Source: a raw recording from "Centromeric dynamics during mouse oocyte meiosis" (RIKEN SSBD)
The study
The collection holds time-lapses on SUMO, PIAS ligases, Sgo2 and PP2A at centromeres, and on centromeric cohesion, in mouse oocytes.

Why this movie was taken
It is one of four recordings listed together of oocytes expressing mEGFP-PIAS1, a SUMO ligase, beside four of the dominant-negative C350S form; this oocyte has the form not marked dn. It was not chosen for what it shows and may be uneventful. Left panel: fluorescence, a maximum projection of 10 planes 2.7 µm apart; green is mEGFP-PIAS1, magenta is H2B-mCherry (chromosomes). Right panel: transmitted light, middle plane only. The field is 30 µm (0.094 µm per pixel). There are 105 frames about 9.46 min apart, from 0 to 983.4 min; the meiotic stage at time 0 is not recorded, and no treatment time is given. Two frames are missing and black. Jumps of the whole field are probably the microscope re-centring. Images are smoothed (gamma 0.8), with fixed contrast per channel, so weak signal may be mostly background; bleaching is uncorrected. The projection hides depth, so overlap of colours need not mean contact.

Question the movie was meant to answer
Where is mEGFP-PIAS1 relative to the chromosomes, and does its distribution change over the recording?

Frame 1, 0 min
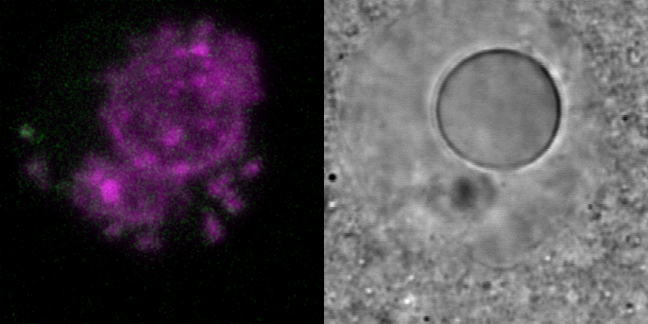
This is a fully grown or nearly grown mouse oocyte still arrested in prophase I, with its nucleus, the germinal vesicle, intact. A smooth nucleoplasm, about 23 µm across, sits within granular cytoplasm and holds a large, dense nucleolus of about 11 µm. H2B-mCherry shows chromatin wrapped around the nucleolus as a partial shell with brighter clumps, probably pericentromeric heterochromatin, plus looser masses and strands farther out. This resembles the surrounded-nucleolus arrangement that, in other work, accompanies transcriptional silencing and readiness to mature. A smaller dark body near a dense chromatin mass may be a second nucleolus.

Normally, Cdk1 activation dissolves the envelope and nucleolus, and chromosomes condense as bivalents. A spindle then aligns them, and separase cleaves arm cohesin while Sgo2–PP2A protects centromeric cohesin, so homologues part and a polar body forms. SUMO ligases such as PIAS1 attach SUMO to chromatin and centromere proteins and could tune these steps.

The movie asks where PIAS1 sits as this proceeds. mEGFP-PIAS1 is weak but already nuclear, and within the nucleus it follows the chromatin: it is about twice as bright over H2B as beside it and almost absent from the cytoplasm. Its brightest focus lies on a small, weakly labelled chromatin patch away from the main mass. This fits a nuclear SUMO ligase loosely bound to chromatin, although a projection through thicker nucleus would also brighten the centre.

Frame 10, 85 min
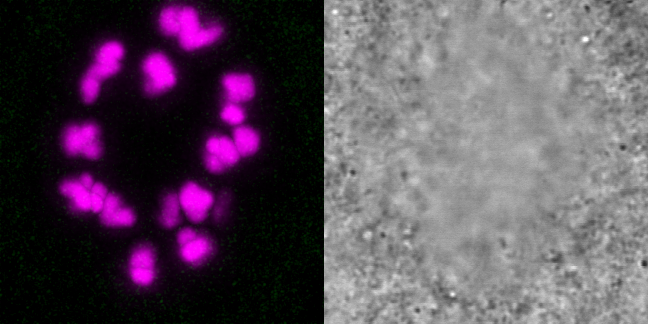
The oocyte has resumed meiosis. Germinal vesicle breakdown occurred abruptly between 19 and 28 min: the intact nucleolus vanished, leaving only a small round body that may be a remnant, and the smooth nuclear outline was lost. Cdk1 activation probably drove this by phosphorylating lamins, nuclear pore and nucleolar proteins. Condensation was slower. H2B-mCherry chromatin formed tangled, elongated chromosomes by 28 min, then compact, separate bodies by 57 min, probably bivalents with homologues still joined; their brightness fits denser packing.

By 85 min the bivalents have spread around an empty, organelle-poor centre. In other mouse oocytes, chromosomes move along the surface of a spherical spindle to the rim of the future equator and form a prometaphase belt [PMC12457643]; that probably explains this arrangement, although microtubules are unlabelled here.

Nuclear and chromatin-associated mEGFP-PIAS1 left in the same window. It was unchanged at 9 min, had dropped to about a third over chromatin by 19 min, while the nucleolus was still whole, and was at background by 28 min. So steep a loss after a steady start is unlikely to be bleaching. A nuclear envelope that leaks before the nucleolus dissolves, followed by dilution into the large cytoplasm, is the likeliest cause; release from condensing chromatin could contribute. No PIAS1 enrichment is detectable on the bivalents.

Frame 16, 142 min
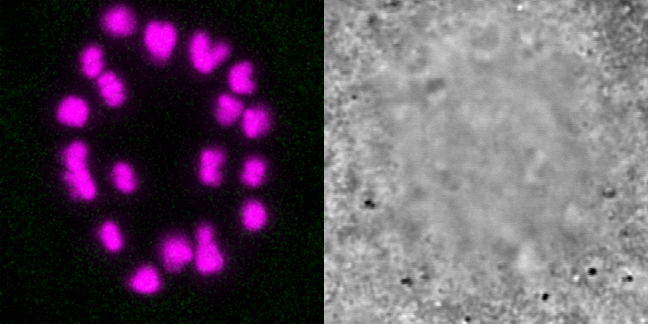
The bivalents have sorted themselves into an evenly spaced ring, a clearer prometaphase belt than at 85 min. Crowded groups loosened mainly between about 104 and 132 min. By 142 min, roughly 18–20 compact bodies can be told apart, close to the 20 bivalents expected in mouse, with no sign of homologues separating. From 132 to 142 min they changed place little, so the arrangement is settling.

The ring hardly widened, so this was mostly redistribution around it. In other mouse oocytes, chromosome arms are pushed outward by motors on the microtubule ball and slide over its surface, and the belt exposes kinetochores to microtubules from both sides before stable attachment. That probably applies here. The few bodies inside the ring may lie above or below it in the projection.

mEGFP-PIAS1 still shows no chromosomal or centromeric enrichment. A faint diffuse haze has begun to rise, however, both inside the ring and, more strongly, in the granular cytoplasm around it. Newly made PIAS1 is probably building up in the cytoplasm and is kept partly out of the spindle region, perhaps simply because organelles and cytosol are thinner there or because some haze is autofluorescence.

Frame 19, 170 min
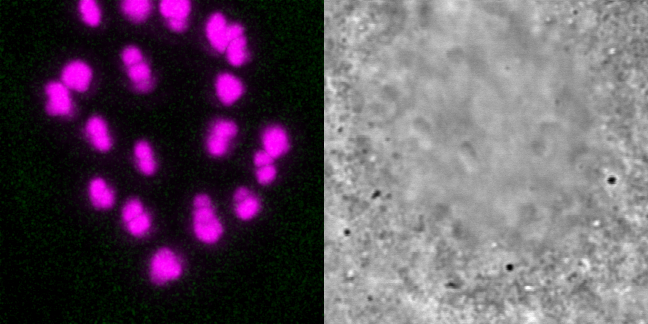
The oocyte is still in prometaphase I, and its chromosome belt is being remodelled rather than settling as I suggested at 142 min. The ring has become irregular and tapered at one end, widening from about 20 to 23 µm. Much of the shared displacement by 170 min is whole-field drift, but neighbours also moved relative to one another. Two touching bivalents on one flank parted between 161 and 170 min, one going outward and one inward, and a pair opposite touched briefly at 161 min before parting. These are probably whole bivalents changing neighbours, not homologues segregating.

Several bodies are clearly two-lobed, with a narrow waist but no gap opening. Homologues thus probably remain linked by chiasmata and arm cohesin. Pulling by early, unstable kinetochore attachments, or motors acting on the arms, could explain the reshuffling; the spindle may also be starting to elongate or tilt, which a projection cannot resolve.

mEGFP-PIAS1 remains near noise, with no chromosomal or centromeric foci.

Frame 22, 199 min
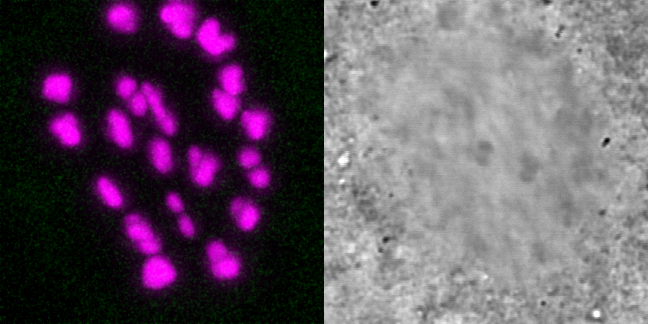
The bivalents are coming under stretching force, and a common axis is emerging, so the spindle is probably turning from a ball into a bipolar structure, about 2.9 h after germinal vesicle breakdown. Many inner and flank bivalents are now elongated in roughly the same direction, and one inner bivalent has become longer and thinner. Another, free of its neighbour by 180 min, was two-lobed by 189 min and by 199 min had two small lobes barely joined.

This is unlikely to be anaphase: counting such paired lobes as single bivalents still gives about 20. More likely, homologous kinetochores are pulled towards opposite poles while chiasmata hold, although rotation relative to the projection could also expose the lobes.

One bivalent moved from the rim about 3 µm inward between 180 and 189 min, perhaps early congression. Others remain on the rim, so there is no metaphase plate yet.

mEGFP-PIAS1 shows no enrichment, even at the exposed bivalent ends.

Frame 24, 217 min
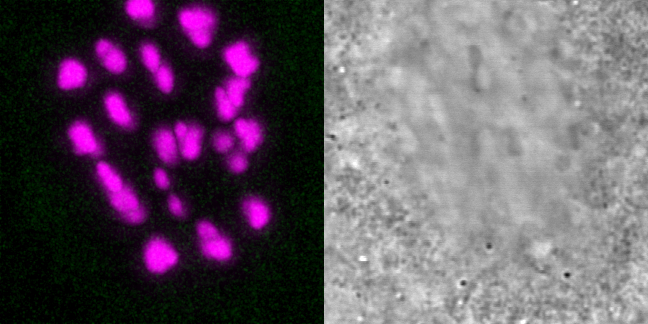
The bipolar spindle appears to be narrowing around the bivalents, which still oscillate under tension rather than settle on a plate. After allowing for field drift, the flanks have drawn together by about 2 µm across the middle of the belt, and two central bivalents have come side by side. A faint, two-lobed bivalent has moved inward from the flank. In other oocytes a microtubule ball elongates into a barrel, which could cause this narrowing, though rotation in the projection could contribute.

The tension is uneven and reversible. One inner bivalent, long and thin at 199 min, had developed a clear waist by 208 min, whereas its two-lobed neighbour stayed stretched at 208 min and was compact by 217 min. Kinetochores are therefore probably gaining and losing attachments, although tilting could also shorten it. In the smallest bivalent, a dark gap now separates lobes about 3 µm apart; a thin chiasmatic link may be undetected, but loss of linkage cannot be excluded. This is not a coordinated anaphase.

mEGFP-PIAS1 still shows no chromosomal enrichment.

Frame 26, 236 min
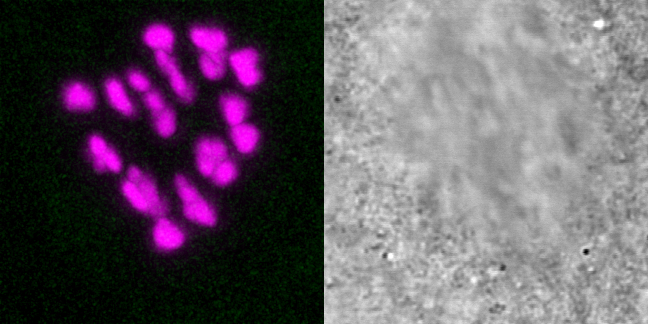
The spindle now has a clear axis, and the bivalents are probably congressing along it. Their spread along the direction they share fell from about 22 to 16 µm, while their spread across it barely changed. The narrowing at 217 min has therefore given way to shortening along the axis, although tilting of the spindle in depth could produce the same effect. Balanced kinetochore pulling, with motors pushing on the arms, may drive this. Bodies at both ends remain far from the middle, so there is still no plate.

Tension persists: one upper bivalent stayed long and thin. The two side-by-side central bivalents separated by 227 min, and one probably then lined up end to end with a faint two-lobed neighbour, forming a three-lobed chain in projection.

The smallest bivalent's lobes had not moved farther apart by 227 min, which argues against progressive separation. By 236 min overlap hides them, so their linkage remains unresolved.

mEGFP-PIAS1 still shows no chromosomal enrichment.

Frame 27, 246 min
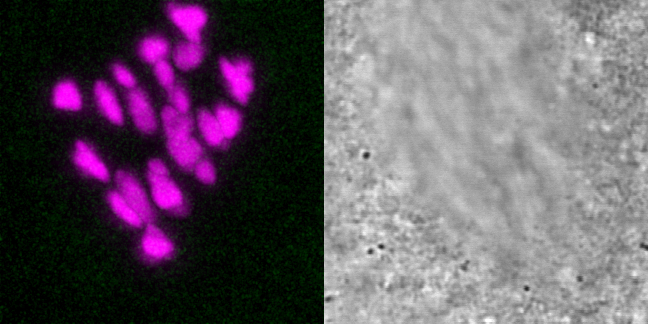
The meiosis I spindle can now be seen for itself: fine parallel streaks cross the organelle-poor zone in transmitted light, running the same way as the long axes of most bivalents. This alignment emerged gradually from about 199 min and was already clear by 236 min. The streaks are probably microtubule bundles, so the bipolar axis no longer rests on chromosome shape alone.

Congression is continuing, but unevenly. After allowing for drift, bivalents on one flank and a lower one moved about 1.5–2 µm inward, filling the previously empty centre. The top two-lobed bivalent instead moved about 2 µm outward, so overall spread along the axis did not keep shrinking as it did up to 236 min, and there is still no plate.

Tension is also redistributing. The long, thin upper bivalent now has two lobes and a narrow waist, whereas the two lower lobes of the three-lobed chain have become one smooth oval; changing kinetochore pulling could explain both, but tilting or overlap of neighbours could equally produce the oval. No coordinated separation of homologues is visible.

mEGFP-PIAS1 is no longer only noise: a diffuse haze has risen steadily through the cytoplasm since about 85 min, probably because new protein is being made. It shows no enrichment on chromosomes or the streaked spindle region.

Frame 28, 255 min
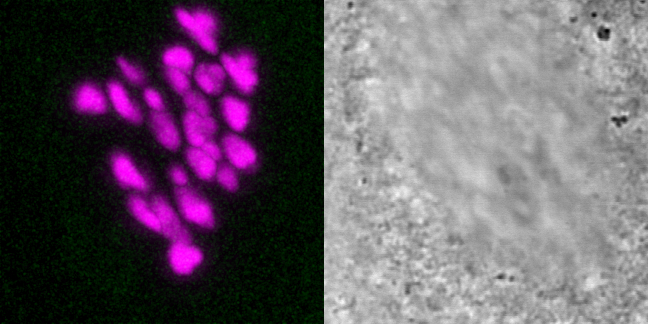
The bivalents are still jostling within the bipolar spindle, and congression did not advance over this interval. After allowing for about 2.5 µm of shared drift, the chromosome group narrowed by roughly 1–1.5 µm across the axis, while its spread along the axis stayed near 17–18 µm. A slimming spindle could cause this, but so could rotation in the projection.

Neighbours slid past one another: two side-by-side bivalents on one flank now lie about 3.6 µm apart along the axis, each still compact. Most probably these are whole bivalents pulled unequally, not parting homologues. In a lower bivalent, a small lobe sits about 1 µm farther from its larger partner across a narrow waist, consistent with renewed kinetochore tension, if both lobes belong to one bivalent.

The smooth central oval I read at 246 min as redistributed tension has resolved into several lobes, so overlap explains it better.

mEGFP-PIAS1 still shows no detectable enrichment.

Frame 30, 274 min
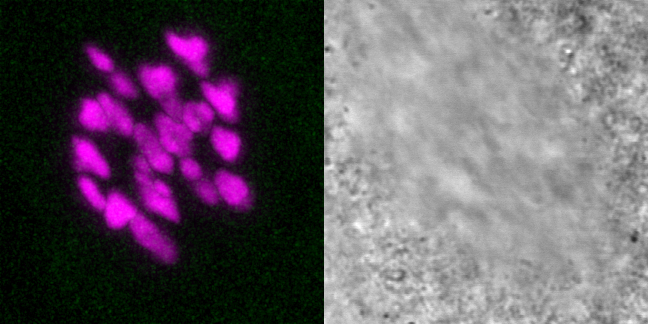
The bivalents are now almost all aligned with the spindle axis, but they still move along it individually, so biorientation is probably improving without stable alignment. The parallel streaks remain visible and run the same way. Overall spread along and across the axis barely changed, and there is no metaphase plate.

Two opposite movements cancelled out. The bright bivalent at the lower end moved about 3–4 µm inward relative to its neighbours, mostly by 265 min, while the fainter one beside it probably slid outward past it. At the other end, a pair of small bodies moved about 3 µm outward after 265 min, while most neighbours stayed put or drifted the other way. The pair stayed about 3.5 µm apart in line with the axis, suggesting a stretched bivalent with an undetected chiasmatic link, though two independent chromosomes pulled alike remain possible. Changing kinetochore attachments and motors on the arms could drive both movements. There is no sign of anaphase.

The mEGFP-PIAS1 haze keeps rising and now fills the spindle region almost as strongly as the surrounding cytoplasm, so little excludes it from there. It is not clearly enriched on chromosomes or spindle.

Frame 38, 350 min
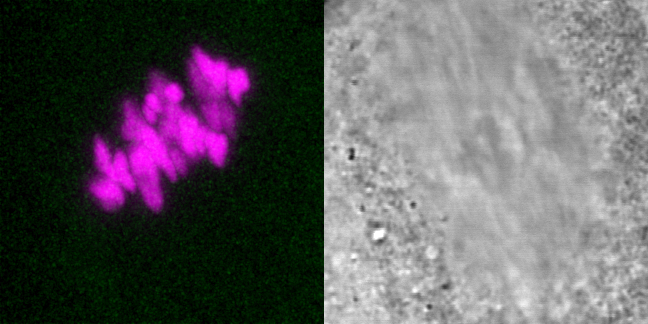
The bivalents have congressed into a broad metaphase I plate, about 5.4 h after germinal vesicle breakdown. Their spread along the spindle axis fell from about 18–20 to 10–11 µm in two steps, at 274–293 min and again at 331–350 min, while the plate remains about 18 µm long. Most chromosomes are elongated across it, roughly parallel to the clearer spindle streaks, so homologous kinetochores are probably now pulled stably towards opposite poles while chiasmata resist. Both streaks and chromosomes have turned together towards a steeper angle; spindle rotation into the imaging plane could exaggerate the narrowing.

The small pair noted at 274 min probably lagged on the poleward side until about 331 min, moving together and staying about 3.5–4 µm apart, which favours a stretched, linked bivalent. By 350 min it no longer stood apart, perhaps having joined the plate. Individual bivalents still project from the ragged band, but no coordinated separation is visible.

mEGFP-PIAS1 may be starting to collect on the chromosomes. A faint, diffuse excess, about a fifth above the nearby haze, now covers the plate, up from about a tenth at 274 min. It forms no foci at bivalent ends and no structure on the spindle. H2B brightness barely changed, so leakage from the H2B signal is an unlikely cause.

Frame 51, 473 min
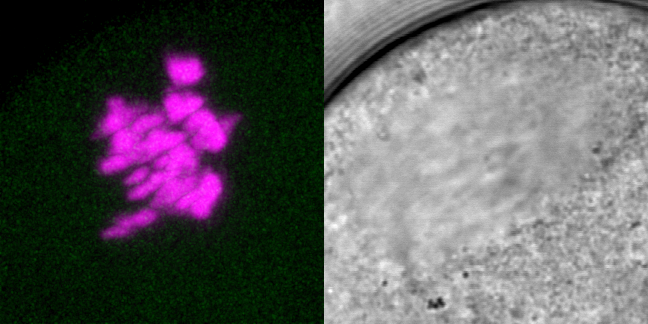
The oocyte is still in metaphase I about 7.5 h after germinal vesicle breakdown, and its spindle has reoriented. The streaks and bivalent axes turned by roughly 70–80°, almost all of it between 350 and 397 min and in two bursts, then held that angle, and they now run roughly parallel to the nearby cortex. The chromosome mass moved about 6 µm closer to this cortex after 369 min. In other mouse oocytes, actin drives spindle migration; that may be happening, but the whole oocyte could also have rolled.

The plate has become looser and more oblique in projection, probably through tilt plus unstable alignment. An isolated chromosome on one poleward side returned to the group by 454 min, consistent with congression, while another protrudes from the plate's end. Bivalents remain stretched along the axis without coordinated separation, so widespread cohesin cleavage is unlikely yet.

PIAS1 is now visibly, if weakly, on the bivalents. mEGFP-PIAS1 over the chromosomes is about 1.4 times the nearby haze, spread along them rather than gathered in foci. The medium outside the oocyte is much darker than the cytoplasm, and the cytoplasmic haze has climbed steadily for hours, so most of it is probably accumulating fusion protein rather than detector noise or autofluorescence.

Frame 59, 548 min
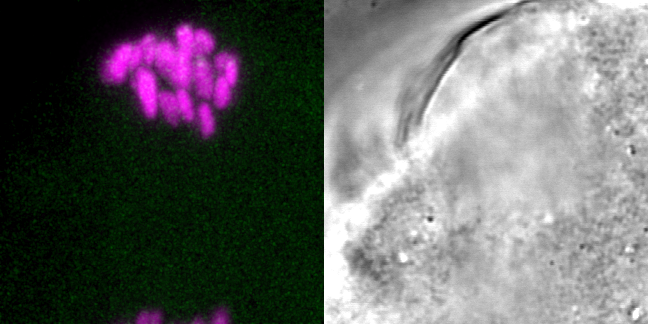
The oocyte has entered anaphase I, with homologues parting in a coordinated way between 530 and 548 min, roughly 8.4–8.7 h after germinal vesicle breakdown. The looseness noted at 473 min was temporary: by 501 min the bivalents had drawn into a tighter, parallel plate, and spindle streaks were clear at 520 min. At 530 min the plate was a little broader along the axis but still whole. One chromosome sat at the plate's end, so this did not block anaphase.

At 548 min two chromosome sets lie about 22 µm apart, with no chromatin visible between them, the farther one mostly out of view. This implies that separase cleaved arm cohesin and released chiasmata; the chromosomes are presumably dyads held by protected centromeric cohesin. The spindle axis has also swung steeper.

The near set lies within a cortical bulge bordered by a notch, probably an emerging polar body and early furrow.

PIAS1 was loading onto the bivalents before they separated: its diffuse excess over the plate grew to about 1.6 times the nearby haze by 520 min. At 548 min the near set is still enriched and now carries several small, weak foci, the first punctate chromosomal signal in this oocyte.

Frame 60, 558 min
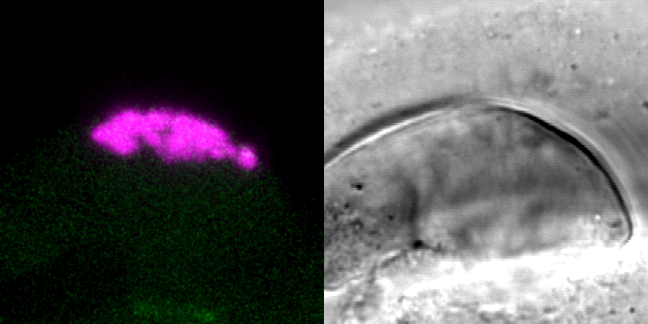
The oocyte is passing from late anaphase to telophase I, with one set of dyads packing together under the cortex of a forming first polar body. Chromosomes separately visible at 548 min now form a nearly continuous curved band, thinned along the spindle axis from about 9–10 to 5 µm. Poleward pulling and mutual chromosome packing probably cause this, although rotation could exaggerate it. One small chromosome trails at the band's edge. The bulge is now a clear dome, with sharp indentations at its base about 10 µm from the chromosomes. This supports an actomyosin furrow, but one plane cannot show whether it has closed. The sister set lies outside the field, so further separation cannot be measured.

A faint mEGFP-PIAS1 patch has appeared about 16 µm from the dyads, on the oocyte side and without H2B. It could mark the spindle midzone or the region beside the hidden set, but one frame is insufficient to decide or exclude autofluorescence. In C. elegans oocytes the PIAS orthologue GEI-17 does collect between separating homologues in early anaphase I [PMC6679583]. The polar-body dyads keep a weak, mostly diffuse PIAS1 signal, about twice the polar-body haze, with a brighter point at the trailing chromosome.

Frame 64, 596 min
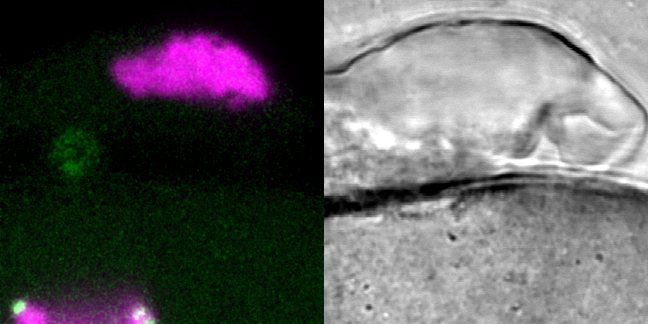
The oocyte is completing first polar body cytokinesis, and the uncertain mEGFP-PIAS1 patch at 558 min is probably the central-spindle midzone maturing into a midbody. It persists as a roughly 7 µm bar at 567 min, becomes a disc from 577 min, and is a hollow-looking ring about 4–5 µm wide by 596 min, roughly midway between the two chromosome sets and free of H2B. The bar-to-disc change suggests rotation, while the shrinkage fits furrow-driven compaction. A clear boundary and a haze-free gap now separate polar body from oocyte, although an intercellular bridge may remain at the ring.

The polar body dyads have merged into a thicker, smoother mass, after the straggler rejoined by 567 min; crowding, decondensation or rotation could explain this. Their weak PIAS1 signal fell by more than a third between 558 and 586 min while H2B stayed bright, so PIAS1 is probably leaving them or being lost in the small polar body.

The oocyte's own set has entered view, with two bright mEGFP-PIAS1 foci about 11 µm apart beside or over its chromatin. They could mark centromeres, spindle poles or aggregates, and when they formed is unknown. The polar body dyads lack comparable foci.

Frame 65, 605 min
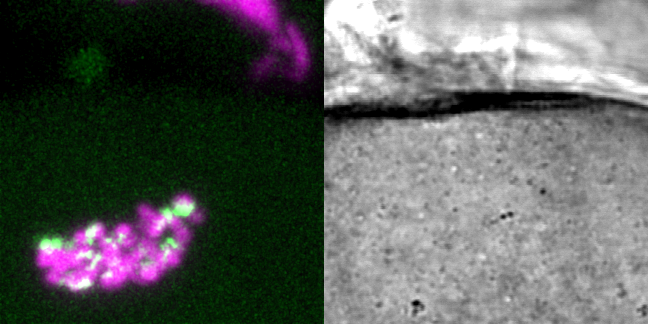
The oocyte's retained dyads, now wholly in view after re-centring, carry many intense mEGFP-PIAS1 foci, the first strong, punctate enrichment in this movie; before anaphase the bivalents had only a weak, diffuse coat. The dyads form a lumpy, still condensed band about 15 µm long, with no sign of a re-forming nucleus, as expected for an oocyte passing directly towards meiosis II. Roughly ten spots and short streaks overlap the H2B, with larger clusters at both ends, so the two foci seen at 596 min are part of a wider pattern and probably not spindle poles. Clustered pericentromeres or inter-chromatid axes are plausible sites, but there is no centromere marker. Because this set was mostly hidden from 548 min, the foci may predate this frame.

The visible polar body chromatin still lacks strong foci, perhaps reflecting a different cytoplasm, limited PIAS1 supply or depth. It now reaches several micrometres closer to the midbody's level, with a trailing hook, so the polar body probably shifted or rotated. The probable midbody persists, slightly smaller and dimmer, consistent with maturation or defocus.

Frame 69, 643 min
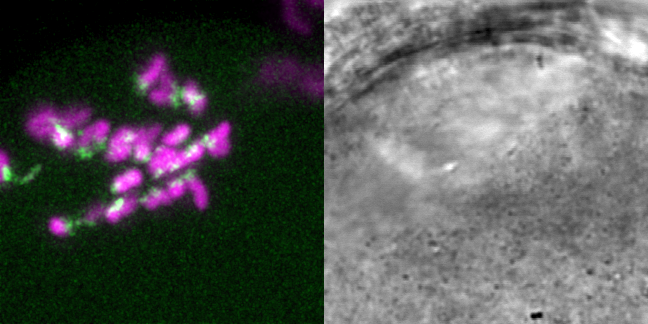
The oocyte has entered prometaphase II without re-forming a nucleus, and a new spindle is probably assembling around its dyads. The packed band loosened from one end by 615 min, opened into separate rods by 624 min, and by 643 min lay scattered both along and across a clear, organelle-poor zone beneath the cortex. Many rods point along this zone, so microtubules are probably already pulling and pushing them, although rotation in depth may contribute; no plate has formed.

mEGFP-PIAS1 stays on the dyads, often as a spot or streak between two H2B lobes or along a rod's midline. This favours the pericentromeric or inter-chromatid sites proposed at 605 min. The brightest clusters have become smaller and more dispersed, perhaps through chromosome spreading, release or depth. By 643 min a thin, beaded PIAS1 thread with faint H2B reaches towards a small outlying chromosome: possibly stretched pericentromeric chromatin, though premature sister separation or chance overlap remains possible.

The probable midbody is no longer seen, but refocusing and re-centring could hide it.

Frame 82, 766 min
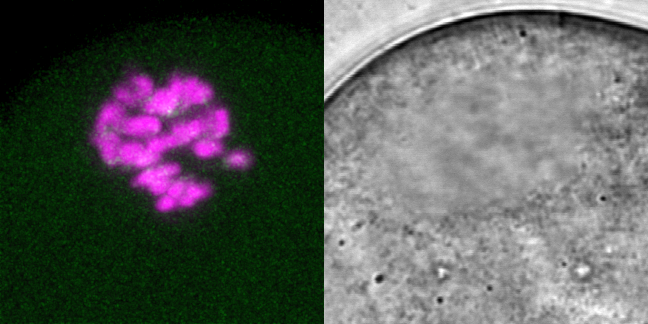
The oocyte is gathering its dyads within the meiosis II spindle region while PIAS1 on them falls sharply, though not completely. mEGFP-PIAS1 spots were already fewer and dimmer at 662 min, strong spots were confined to a few chromosomes by 681–700 min, and from about 719 min the signal has levelled off. The excess over the haze is then about a third of its 615 min value and lies mostly as a diffuse coat with weak spots. H2B-mCherry brightness and edge sharpness and the PIAS1 haze stay similar, so bleaching or defocus explains little of this; release, perhaps through phosphorylation as Cdk1 activity rises, or local turnover is more likely.

The scattered dyads, spread over more than 21 µm at 643 min, form a group about 13–14 µm across by 728 min, inside an oval, organelle-poor zone beneath the cortex. Their rods ran mostly parallel by 747 min, suggesting a shared spindle axis; the rounder arrangement now may reflect tilting, and no narrow plate exists.

One chromosome lay about 3 µm outside the group at 681–700 min, with PIAS1 at one end. Mouse chromosomes are telocentric, so this fits a pericentromeric site. A small chromosome projects again now, perhaps the same one. Sisters show no coordinated separation.

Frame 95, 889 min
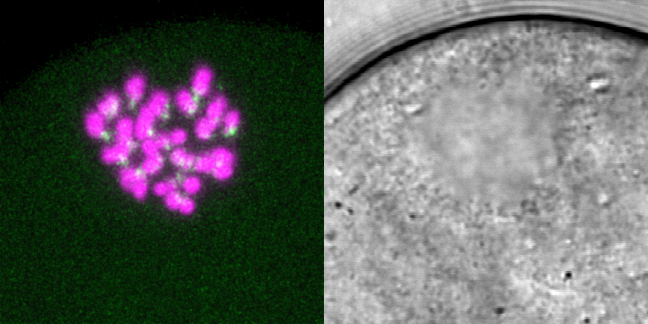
The oocyte is still in prometaphase II: its dyads have turned from parallel rods into a rosette, and PIAS1 has returned to their inner ends. The foci strengthened from 813 min and were clear by 832 min, while the H2B edges grew no sharper and the cytoplasmic PIAS1 haze barely changed. Real re-recruitment is therefore more likely than a return to focus, although the new end-on arrangement may also make the ends easier to see.

By 851 min, roughly 20–25 compact bodies spanned about 17 µm, many with PIAS1 at the end facing inward. Telocentric chromosomes should orient this way when kinetochores are drawn inward and arms pushed out, strengthening the pericentromeric reading. The count favours dyads over general sister separation. One chromosome stood apart from 823 to 842 min, up to about 3 µm from the group, with a beaded PIAS1 tail towards it, suggesting stretched pericentromeric chromatin; it had rejoined by 851 min.

The organelle-poor zone has become smaller and rounder. The spindle may now be viewed end-on, or have shortened or become nearly monopolar. By 889 min the group is tighter, about 15 µm across, and its foci are only slightly weaker, with neither an edge-on plate nor coordinated anaphase II.

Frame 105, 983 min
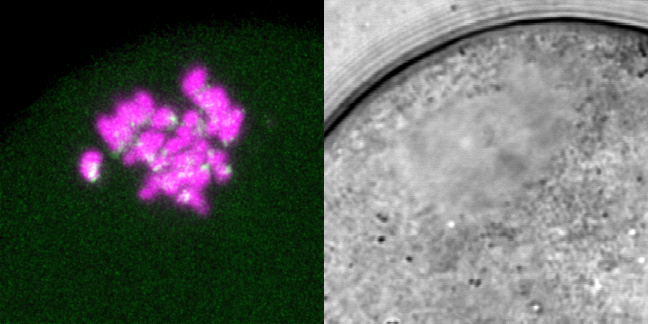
The oocyte remains in meiosis II without a stable plate, about 7 h after anaphase I, when mouse oocytes have usually reached metaphase II. Its rosette persisted to 917 min, loosened into short rows by 936 min, then broke into irregular clumps by 955–964 min. The organelle-poor zone changed from round to oval over the same period, so the spindle has probably elongated or turned towards side view. Unstable kinetochore attachments could explain the reshuffling, though rotation in projection contributes.

By 983 min one chromosome lies about 1 µm clear of the group, carrying mEGFP-PIAS1 near one end. It was not separate at 974 min, and may be an unaligned dyad or a prematurely separated chromatid; no coordinated anaphase II is visible.

PIAS1 foci persist at the strength they regained after 813 min, even where crowding hides which chromosome they belong to. Overall, PIAS1 left the chromatin at nuclear breakdown, came back as a weak coat on metaphase I bivalents, formed strong foci, probably pericentromeric, on the retained dyads, fell to about a third during early meiosis II and then recovered. Anaphase is probably not what allows foci to form: in a sibling oocyte of this set that was not seen to divide, they appeared on the chromosomes at about 480–500 min, a similar time after nuclear breakdown.

